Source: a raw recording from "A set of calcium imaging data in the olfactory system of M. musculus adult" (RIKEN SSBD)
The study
The authors use in vivo two-photon GCaMP imaging at several levels of the olfactory system (sensory neurons, their axon terminals, mitral/tufted cells) to compare activity during nasal airflow and during odors at several dilutions.

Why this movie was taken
It is one trial of a series that also includes increased-airflow trials. The odor is amyl acetate 1:2000 (inferred from the file label 'aa2000'). The field is thought to be olfactory bulb glomeruli with mitral/tufted cell dendrites (inferred); the GCaMP variant is not recorded. Artificial sniffing runs at about one cycle per 0.6 s (inferred). Stimulus times are not recorded; onset near 43 s is inferred from sampled trials of the series, and the offset is unknown. Both panels show the same 505 x 24 µm strip (0.66 µm per pixel, enlarged 3x). Top: gray fluorescence. Bottom: blurred dF/F against the mean of 36-41 s; black no change, red +30%, yellow +80%, white +150% or more, blue -25%, cyan -50%. 253 frames, 0.111 s apart, each the mean of 3 scans, cover 36.0 to 63.9 s of a 70 s recording. There is no motion or bleaching correction, so tissue shifts can mimic signal changes.

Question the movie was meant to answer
Does calcium signal in this strip change around odor delivery, where, in which direction, and with what time course?

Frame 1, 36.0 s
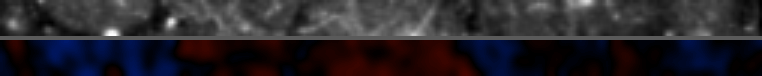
This strip probably crosses several glomeruli of the mouse olfactory bulb, where axons of sensory neurons sharing one odorant receptor excite mitral and tufted cell dendrites. Fine bright processes criss-cross hazy neuropil here, which fits GCaMP-filled dendritic tufts. The darker gaps may be boundaries between glomeruli or vessels, and the few compact bright spots could be somata or thick dendrites cut in cross-section.

In other work, sensory neurons respond to airflow pressure as well as to odorants, so each sniff can drive glomeruli even in clean air. Periglomerular and short-axon cells add inhibition within and between glomeruli, so an odor can excite some outputs and suppress others. The trial will test which way dilute amyl acetate pushes each region on top of the ongoing sniffing, probably from about 43 s.

For now the network is at its pre-odor baseline, but not uniformly quiet. Calcium signal sits slightly above its own 36–41 s mean in a central domain roughly 100 µm wide and a smaller neighbor, and slightly below it in flanking domains. These glomerulus-sized patches suggest units fluctuating separately, perhaps at different sniff phases. Because this frame belongs to the reference window, and tissue motion is uncorrected, a single frame cannot establish that.

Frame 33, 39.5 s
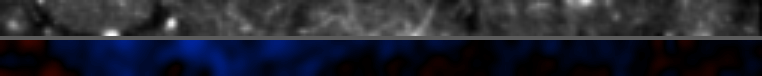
The glomerular network is already rhythmic before the odor, with no sustained response. Averaged over the domain, calcium signal in the central domain goes from about 6% above its mean at 36.1 s to 8% below at 36.4 s and 7% above at 36.7 s, and keeps cycling about every 0.6 s. The broad domain toward the far end swings with it by a similar 13% from trough to peak. This interval matches the inferred sniff, so airflow-sensitive sensory axons are probably driving both with each cycle. The rounded, dark-rimmed glomerulus and its neighbor usually swing about half as much and lag by about 0.1 s, as expected if receptor-specific inputs differ in timing.

The rounded glomerulus also acts on its own: it rises 9–11% at 38.0 and 38.6 s, filling its profile and stopping at its rim, then returns to baseline by 38.9 s. Two stronger sensory volleys or less local inhibition could explain this.

By 39.5 s the rounded glomerulus and its neighbor are in a trough, 4–7% low, while the central and broad domains are already recovering, which again fits the lag. The tissue moves sideways by well under a micron, although slight focus shifts remain possible. Changes this small and reversible set the noise floor for judging amyl acetate.

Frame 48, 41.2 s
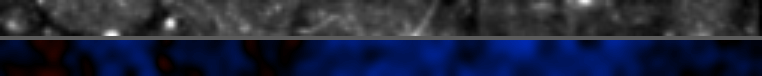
The bulb is still at its pre-odor baseline and keeps its sniff-like rhythm: calcium signal in the central and broad domains is low at 39.4, 40.0–40.1, 40.6 and 41.2 s and higher between. The cycle of about 0.6 s equals the inferred sniff period. Airflow-sensitive sensory neurons may therefore be driving mitral/tufted dendrites with each sniff, with local inhibition helping curtail each rise.

Within a cycle the domains keep an order. The central and broad domains rise first, at 39.7–39.8 and 40.3 s, and the rounded glomerulus's neighbor follows by about 0.1 s, peaking near 39.9 and 40.4 s. The rise at 40.3–40.4 s reaches most of the strip, so excitation does not travel slowly from one glomerulus to another; inputs with slightly different sniff phases explain the order better. The far-end domain barely swings.

Rhythmic focus shifts could contribute: at 40.1 s the tissue jolts by less than half a micron, making paired gains and losses beside bright structures. The broad dip at 41.2 s, about 9% in the central and broad domains, fits this cycle, not yet suppression by amyl acetate.

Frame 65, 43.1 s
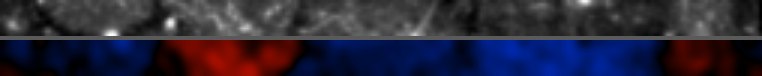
Two glomerulus-sized domains now break away from the shared sniff rhythm, probably the first response to amyl acetate. Until 42.8 s the network keeps its small swings, with calcium high at 41.5, 42.2 and 42.8 s and low at 41.9 and 42.4 s. By 43.1 s most of the strip is in another trough, but calcium signal has risen roughly 15% in the roughly 90 µm neighbor of the rounded glomerulus, and about half as much in a narrower domain near the far end.

The neighbor's dendrites brighten in place and the rise stops at its boundaries, which argues against tissue motion. Probably sensory axons carrying amyl acetate-sensitive receptors are releasing glutamate onto these tufts. Both domains were still at baseline 0.1 s earlier, so calcium rises within one frame, and in two units with separate inputs at once.

The dips elsewhere are close to earlier troughs, with the broad domain slightly deeper at about 12% low, so they do not yet show lateral inhibition. One frame cannot show whether the rise will last.

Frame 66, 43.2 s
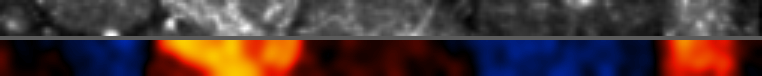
The odor response is now unmistakable: within one 0.11 s frame, calcium signal in the rounded glomerulus's neighbor climbs from about 15% to roughly 55–70% above baseline, and the far-end domain reaches about 35–50%. Both exceed the earlier sniff swings several-fold, and fine processes brighten in place across each domain, so tissue motion is an unlikely cause. The near-simultaneous rise fits one odor pulse reaching sensory neurons with two amyl acetate-sensitive receptors. Glutamate release probably drives dendritic calcium entry, perhaps amplified by tufted cell bursting. The unequal sizes could reflect receptor sensitivity, but also timing or baseline fluorescence.

Inside the neighbor, a less active seam separates a stronger part from a weaker one, so it may hold two glomeruli or two dendritic bundles rather than one unit.

The central domain recovers to about 5% above baseline, as after earlier troughs. The rounded glomerulus and the broad domain before the far end stay slightly low, which could be early lateral inhibition or lingering sniff phase.

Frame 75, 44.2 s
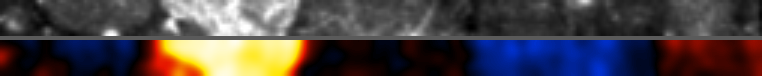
The two responding domains now part ways: one sustains its amyl acetate response while the other fires a brief burst. Calcium signal in the rounded glomerulus's neighbor climbs steeply to about 100% by 43.5 s, then slowly to a domain average near 120% at 44.0 s, about 150% in its brightest part. The far-end domain averages nearly 60% at 43.3–43.4 s, peaking at 70–80% in its core, and falls to about 10% by 44.2 s. Since its partner stays high, loss of odor is an unlikely cause. Local periglomerular inhibition, weaker ongoing receptor drive or adaptation could each cut it short.

The central domain probably gains a weak odor response: its sniff peaks at 43.3 and 43.9–44.0 s reach 12–14%, about twice those before the odor.

The broad domain instead drops to about 8–9% below baseline averaged over each sniff, from about 3% below just before. Its peaks no longer reach baseline and its trough at 44.2 s is about 13% low. A step this prompt favors odor-evoked suppression over drift. Interglomerular inhibition could cause it, but in other work suppressed mitral/tufted calcium was nearly always matched by reduced glutamate input [PMC8059884]. The rounded glomerulus almost stops swinging.

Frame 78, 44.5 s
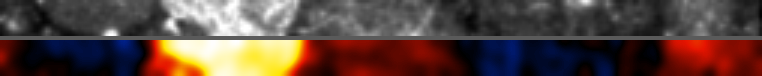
A new sniff cycle now probably lifts most of the network while the strong amyl acetate response holds. After the trough at 44.2–44.3 s, the central domain rises to about 12% above baseline and the far-end domain to about 20%, while the broad domain climbs from about 13% below baseline to 3% below. This lift comes about 0.6 s after the central domain's last rise, as expected if each sniff renews sensory input.

The far-end domain's calcium was therefore not simply shut off after its first burst. Its weaker rebound fits continuing sniff-timed input, reduced perhaps by adaptation or local inhibition. The rounded glomerulus's neighbor rises only slightly, from about 107% to 112% on average, probably because sustained depolarization and slow GCaMP decay blur its sniff swing, although the display tops out in its core.

The broad domain's lift does not undo its suppression: its pre-odor sniff peaks mostly stood several percent above baseline, and this one stays below. A steady loss of drive with the rhythm still riding on it fits better than inhibition that comes and goes with each sniff. The rounded glomerulus stays slightly low and nearly motionless, making it a tentative candidate for lateral inhibition.

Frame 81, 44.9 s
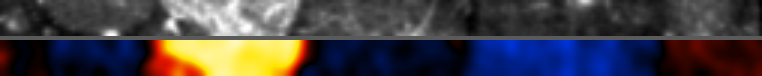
The network now slides into the trough that follows the last sniff-timed lift, and the broad domain reaches the lowest level. By 44.9 s the central domain has dropped from about 12% above baseline to 3% below, and the far-end domain from about 20% to 7% above. The broad domain sinks from 3% to about 14% below. This trough comes roughly 0.6 s after the last, so sensory drive is probably lapsing between sniffs.

The broad domain falls by no more than in its pre-odor swings; it goes lower because it starts lower. Its sharply bounded deficit therefore looks like a standing suppression, by interglomerular inhibition or reduced sensory input, with the ordinary sniff rhythm on top. A local focus shift could contribute.

The rounded glomerulus's neighbor slips from about 112% to 97% on average. Its response is therefore not a flat plateau: falling with the other domains, it probably shows a sniff trough, blurred by slow GCaMP decay, with early adaptation possibly added. The rounded glomerulus itself stays slightly low.

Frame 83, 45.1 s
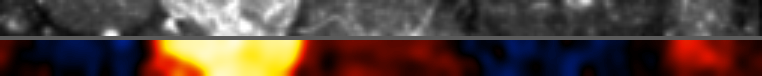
Another sniff, the fourth lift since the odor response began, probably now re-excites the network. Within about 0.2 s, calcium signal in the central domain climbs from 3% below baseline to about 11% above, and in the far-end domain from about 7% to 20%. The broad domain recovers from about 14% to 3% below baseline, again stopping short of its pre-odor peaks. This lift follows the last by roughly 0.6 s and reaches similar levels, so the far-end domain seems to have settled into a smaller, repeating response after its first burst.

The rounded glomerulus's neighbor climbs back from about 97% to 104% on average, which favors a sniff trough over adaptation as the main reason for its recent slip.

The rounded glomerulus barely joins in and stays slightly low, although it swung by about 6% with each sniff before the odor. That strengthens the case for inhibition or lost airflow drive there during amyl acetate. The uneven lift argues against a uniform brightness change, but a slight focus shift could contribute.

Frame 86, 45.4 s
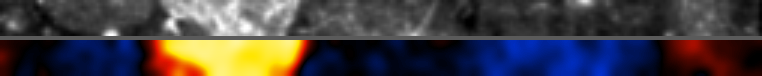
The network drops into another trough of its sniff cycle, probably as sensory drive lapses. Calcium signal holds until about 45.2 s, then falls within roughly 0.2 s: the central domain goes from about 9% above baseline to 3% below, the broad domain from 2% to 13% below, and the far-end domain from about 22% to 10% above. Troughs near 43.6, 44.3, 44.9 and 45.4 s keep the sniff-like interval.

The broad domain falls as fast and as far as it did in pre-odor cycles, so this drop shows the ongoing rhythm, not extra inhibition. What has changed is its level, which no longer reaches baseline at any sniff since the odor response began. So quick a swing is fast for many GCaMP variants, so rhythmic focus shift remains a possible contributor, but it would not explain a lowered mean that began with the odor.

The rounded glomerulus's neighbor also falls, from about 104% to 92%, so it too follows the sniff, with sustained input or slow calcium clearance carrying most of its signal through the gap. The rounded glomerulus remains slightly low and barely follows the swing.

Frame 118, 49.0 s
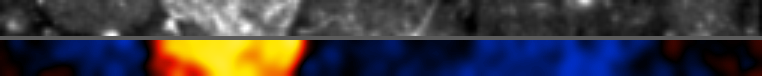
The amyl acetate response now weakens slowly in both excited domains, while each keeps pulsing with the sniff. In the rounded glomerulus's neighbor, calcium peaks slide from about 100% above baseline at 45.8 s to 81% at 48.9 s on average, and its sniff swing of about 17 percentage points becomes plain. Its axons therefore probably release glutamate in sniff-timed bouts over a sustained drive. The far-end domain's peaks fall from about 20% at 45.8 and 47.0 s to 11% at 48.1 s and 4% by 48.7–48.9 s.

Abrupt odor removal should collapse the neighbor faster, so sensory adaptation, synaptic depression or growing presynaptic inhibition seems likelier. An inner patch of the neighbor stays at about three quarters of the level beside it and declines in proportion, so it is less driven rather than faster to adapt.

The central domain's weak early excess also fades to baseline, with its swing intact. The broad domain averages about 8–9% below baseline, near 4% low at peaks and 13% at troughs. The rounded glomerulus stays about 6% low with little swing. Both fit persistent inhibition or withdrawn sensory drive, though slow drift or bleaching could add to the rounded glomerulus's decline.

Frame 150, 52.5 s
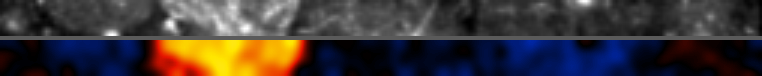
The rounded glomerulus's neighbor is still strongly active more than 9 s after odor onset, and it pulses with every sniff. Calcium signal swings by about 20 percentage points on average, with peaks sliding from about 81% at 49.4 s to 68% at 52.4 s and troughs from about 58% to 51%. The decline has slowed. The swing is larger than early in the response although the average has fallen, as expected if sniff-timed glutamate release persists while the sustained component adapts; relief from indicator saturation could also enlarge it. The same inner patch stays at about three quarters of the level beside it, so some dendrites seem consistently less driven.

The far-end domain averages within 1–2% of baseline but still rises 4–7% with many sniffs. Its airflow or odor drive has therefore not stopped.

The broad domain remains suppressed, averaging about 8% below baseline with peaks that stay below zero, and the rounded glomerulus stays about 6% low with little swing. This persistence fits inhibition or lost sensory drive accompanying the response; drift or bleaching could also hold them low, and recovery after odor offset would help separate these.

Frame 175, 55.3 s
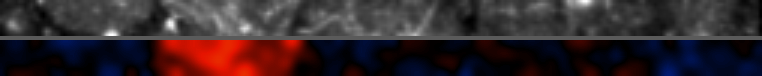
The strong amyl acetate response now collapses, probably because the odor has ended. Until 54.8 s the rounded glomerulus's neighbor pulses with each sniff between about 44% and 64% above baseline on average. It reaches an ordinary trough of 43% at 55.1 s, but the next lift never comes: calcium falls to 32% at 55.2 s and 23% at 55.3 s. A missing sniff response, about 12 s after onset, fits sensory axons that have stopped releasing odor-driven glutamate while dendritic calcium clears.

The broad domain does rise on time, from 14% below baseline at 55.1 s to 1% above at 55.3 s, its first return above baseline since odor onset. Release as the neighbor fails argues against bleaching or steady drift and favors odor-evoked suppression, through interglomerular inhibition or reduced sensory input. The rounded glomerulus recovers to about 2% below.

The far-end domain still rose 4–8% with sniffs at 52.9, 54.2 and 54.7 s, but by 55.3 s it drops about 4% below baseline instead. Its faded response therefore still contained some odor drive until now.

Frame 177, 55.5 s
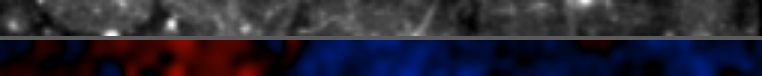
The rounded glomerulus's neighbor has now nearly finished shutting down, which supports odor offset as the cause. Its calcium signal falls from about 23% to 7% above baseline in 0.2 s, with the larger step first. This decelerating decline fits dendritic calcium being extruded and buffered, with GCaMP releasing it, after sensory axons stop releasing odor-driven glutamate.

As the neighbor falls, the rounded glomerulus climbs from about 2% below baseline to 2% above, after staying low since odor onset. That timing fits release from inhibition by its neighbor, perhaps with a small rebound, or restored airflow drive; a sniff-timed rise alone is less likely, because it hardly rose with sniffs during the odor.

The central domain meanwhile sinks to about 8% below baseline, an ordinary sniff trough. The broad domain peaks about 3% above baseline at 55.4 s and is about 3% below by 55.5 s. This is a normal sniff lift regaining part of its pre-odor height, above every peak seen during the odor, so it supports release from suppression. The far-end domain slides to 7% below baseline.

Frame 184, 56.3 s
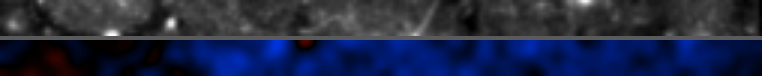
The strongly driven neighbor now undershoots its pre-odor level while the sniff rhythm continues around it. Its calcium signal slides from about 7% above baseline through zero near 55.6–55.7 s to about 11% below by 56.3 s. It shows no clear lift when other domains rise at 55.9 s. Adapted sensory axons, lingering presynaptic inhibition or afterhyperpolarization could leave its dendrites less responsive to airflow, though bleaching could deepen the dip.

The far-end domain, the other amyl acetate responder, sinks in parallel to about 9% below baseline and also stops swinging. Because its recent odor response was small, activity-dependent bleaching explains this poorly; adaptation or inhibition fits better.

At 55.9 s the broad domain rises to about 6% above baseline, then falls to about 7% below by 56.2 s. Its full pre-odor swing and level are back within one or two sniffs of the neighbor's collapse, which supports release from odor-evoked suppression. The rounded glomerulus rises to 4–6% above baseline at 55.9–56.1 s before easing to baseline, so its sniff swing has returned too. The central domain stays slightly low, barely regaining baseline.

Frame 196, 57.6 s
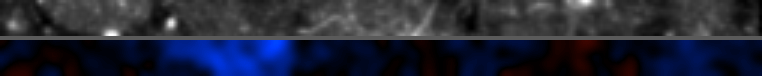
The formerly strongest responder sinks further below its pre-odor level and nearly drops out of the sniff rhythm, while most neighbors resume it. Calcium signal in the rounded glomerulus's neighbor averages about 15% below baseline, down from 11%, and 20–25% below in its deepest patches, in its middle and toward the central domain. Its sniff swing is about 2%, against 6% before the odor. Meanwhile the central and broad domains rise at 56.5 and 57.1 s, fall by 56.8 and 57.4 s, and begin another lift at 57.6 s.

The deficit fills the responding domain and stops near its edges, so uniform bleaching or focus drift explains it poorly, though bleaching worsened by strong GCaMP activation remains possible. More probably, adapted sensory axons, presynaptic inhibition or afterhyperpolarization have removed tonic airflow-driven activity.

The broad domain's peaks reach about 4–7% above baseline, well above its odor-period peaks, and still fit release from suppression. The rounded glomerulus also rises by about 4%, roughly 0.1–0.2 s after the others at 56.7 and 57.2 s, so it has regained its later sniff timing. The far-end domain stays 6–10% low with almost no swing.

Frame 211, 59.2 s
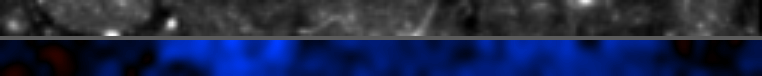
The two amyl acetate responders now part ways in recovery. The far-end domain, held about 5–10% below baseline since shortly after odor offset, returns to baseline within about 0.2 s at 58.1–58.3 s, across its whole width, and reaches about 4% above at 59.0 s. So abrupt a return fits renewed sensory drive or sudden release from inhibition, not bleaching or slow drift.

The former strongest responder has stopped sinking but shows no recovery. Calcium signal in the rounded glomerulus's neighbor stays about 16% below baseline on average, with little lift as others rise. More than 3 s after its response collapsed, this is long for a brief afterhyperpolarization. Adapted sensory axons or lingering presynaptic inhibition seem likelier, though activity-dependent bleaching would also hold it level.

Around it the sniff rhythm continues. The central domain rises to about 3% and the broad domain to about 5% above baseline at 58.3–58.4 s; both fall by 58.6–58.7 s, recover at 58.9 s, then drop to about 9% and 12% below. The broad domain's troughs are deep but its peaks still cross baseline, which they never did during the strong odor response. The rounded glomerulus rises about 3% at 59.0 s, slightly after the others.

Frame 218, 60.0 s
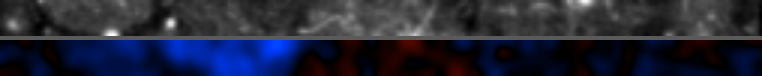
The former strongest responder remains largely uncoupled from the sniff rhythm, while the domains beside it complete another cycle. Calcium signal in the rounded glomerulus's neighbor holds about 15–17% below baseline on average, with its deepest patches fixed. Meanwhile the central and broad domains climb from about 9–12% below to 4% above by 59.5 s, fall back by 59.8 s, and start another lift at 60.0 s. A shared focus shift should probably disturb the neighbor too, so its steadiness favors renewed sniff-timed input to the others.

Four seconds after the response collapsed, adapted sensory axons, presynaptic inhibition or activity-dependent bleaching all still fit the neighbor's deficit; a brief afterhyperpolarization does not.

The rounded glomerulus is still about 6% below baseline as the central domain rises at 60.0 s, again suggesting a later sniff phase. The far-end domain varies by only a few percent around baseline. It has therefore held its recovery from the post-odor dip, although a clear sniff response has not yet returned.

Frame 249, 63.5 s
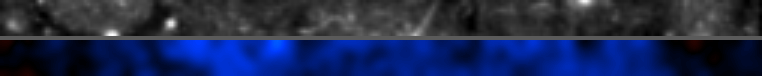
The far-end domain now regains a sniff rhythm: its calcium peaks reach about 8% above baseline at 60.8 s and 5–7% at 61.4, 62.0, 62.6 and 63.2 s, slightly later than the central domain's. Its average also rises a few percent above baseline. Its sensory axons have therefore probably recovered their airflow drive, with a swing of about 7%, larger than before the odor.

The former strongest responder still shows no recovery about 8 s after its response collapsed: calcium signal in the rounded glomerulus's neighbor stays about 15% below baseline, with the same deepest patches and only a 2% swing. In other work, 30 s of odor weakened glomerular responses for minutes, mainly through peripheral adaptation [PMC4585128], so slow sensory recovery is plausible after 12 s here. So unchanging a deficit also keeps activity-dependent bleaching possible.

The central domain keeps swinging between about 7% above and 12% below baseline and the broad domain moves with it, ending in a trough about 13% below at 63.5 s. The broad domain's average drifts down to about 5% below, with peaks still near or above baseline. Slow drift or bleaching may add to this, but it remains above its odor-period average. The rounded glomerulus follows with its own later rhythm.

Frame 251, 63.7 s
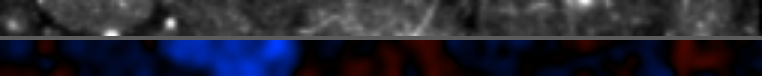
Another sniff probably re-excites most of the network while the former strongest responder barely joins in. Within 0.2 s, calcium signal in the central domain climbs from roughly 12% below baseline to 2% above, and the broad domain from about 13% below to near baseline. The far-end domain rises from just below baseline to about 5% above, another cycle of its recovered airflow response. So quick a recovery shows that the low values at 63.5 s were mostly a sniff trough, with little slow drift or bleaching in these domains.

The rounded glomerulus's neighbor moves only from about 18% to 14% below baseline, with a sharp edge against the rising central domain. Some of this small lift could be light scattered from its neighbors. A uniform focus shift should probably change it as much as the others, so its deficit is local to the glomerulus that amyl acetate drove hardest. Activity-dependent bleaching could lower its baseline but would not by itself remove most of its sniff swing, so adapted sensory axons or lingering presynaptic inhibition probably contribute.

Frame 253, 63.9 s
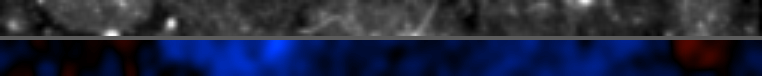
The network slides toward another sniff trough, but the far-end domain lags behind. In 0.2 s, calcium signal in the central domain falls from about 2% above baseline to 5% below, and the broad domain from near baseline to about 9% below. The far-end domain instead edges up to about 6% above at 63.8 s and is still about 4% above at 63.9 s, with sharp edges. A shared focus shift explains these opposite movements poorly. Its sensory axons probably receive airflow drive about 0.1 s later or release for longer, and this cycle again fits a recovered airflow response in this odor-driven domain.

The rounded glomerulus stays near baseline, rising slightly as the others fall, in keeping with its later timing. Its strongly odor-driven neighbor remains about 15% below baseline in the same patches, with almost no visible sniff swing. The recording therefore ends before that glomerulus recovers, leaving sensory adaptation, presynaptic inhibition and activity-dependent bleaching unresolved as causes.

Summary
In this olfactory bulb strip, sensory axons probably excite mitral/tufted dendrites glomerulus by glomerulus, while local interneurons restrain them. From 36 to 42.8 s, calcium signal swung every 0.60 s, by about 13% in the central and broad domains and 6% in the rounded glomerulus and its neighbor. This fits airflow-driven input at each artificial sniff, though rhythmic focus shifts could contribute.

At 43.1 s two domains broke away, probably driven by amyl acetate. The roughly 90 µm neighbor of the rounded glomerulus averaged about 120% above baseline at 44.0 s (150% in its core), declining to about 70% by 49 s and 55% by 53–55 s while pulsing with each sniff by up to 20 points. The far-end domain averaged nearly 60% at 43.3 s, then gave smaller, fading sniff-timed rises. The central domain gained a weak early excess. The broad domain stepped down to about 8% below baseline, and the rounded glomerulus lost most of its swing.

At 55.2 s the neighbor's next sniff lift failed and it collapsed, probably at odor offset; the broad and rounded domains recovered within a sniff or two. Both responders then undershot: the far-end domain recovered abruptly near 58.2 s, while the neighbor stayed about 15% low to 63.9 s.

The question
Largely answered. Calcium signal clearly rises in two separate domains: the neighbor for about 12 s (43.1–55.1 s), and the far-end domain as a burst (43.1–44.2 s) with sniff-timed rises after it (44.5, 47.0, 54.2 s). The central domain rises weakly (43.3–45 s).

Decreases also occur. The broad domain's sniff-averaged level is lower from 43.1 to 55.1 s and returns by 55.9 s, so drift or bleaching explains it poorly. The rounded glomerulus is lower and nearly loses its swing over the same period, though its decline is gradual. After the response, the neighbor (56–63.9 s) and the far-end domain (55.3–58.1 s) undershoot.

A companion increased-airflow trial of what appears to be the same strip helps: there the neighbor, rounded, central and broad domains all rise, but the far-end domain does not. The far-end burst and the broad suppression are therefore not what added airflow alone produces. Stimulus times are inferred, motion and bleaching are uncorrected, and the display saturates at +150%. This remains one odor trial.

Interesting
1. The neighbor stays about 15% low for more than 6 s and its sniff swing shrinks from about 6% to 2%. Strong drive may leave a glomerulus temporarily less sensitive to airflow; it also undershoots, by about 10%, after increased airflow. Bleaching could contribute there, but the far-end domain's undershoot reversed within about 0.2 s, so at least that one is physiological. Adaptation is plausible: 30 s of odor weakened glomerular responses for minutes in other work [PMC4585128]. Longer recordings, a calcium-insensitive reference fluorophore and GABA-B blockade would help.

2. The broad domain is suppressed by amyl acetate but excited by increased airflow. Interglomerular inhibition is one explanation; another is reduced input, since suppressed mitral/tufted calcium nearly always came with suppressed glutamate signal in other work [PMC8059884]. I am fairly confident of the change, not the mechanism. Imaging sensory terminals or glutamate with dendritic calcium would separate these.

3. The domains follow sniffs at different phases: before the odor, the rounded glomerulus and its neighbor lag the central domain by about 0.1 s, and late in the recording the far-end domain lags similarly. Receptor-specific airflow timing or inhibition could set this. Confidence is moderate, because frames are 0.11 s apart. Recording airflow, faster imaging and pausing the sniffing, with motion correction, would test it.

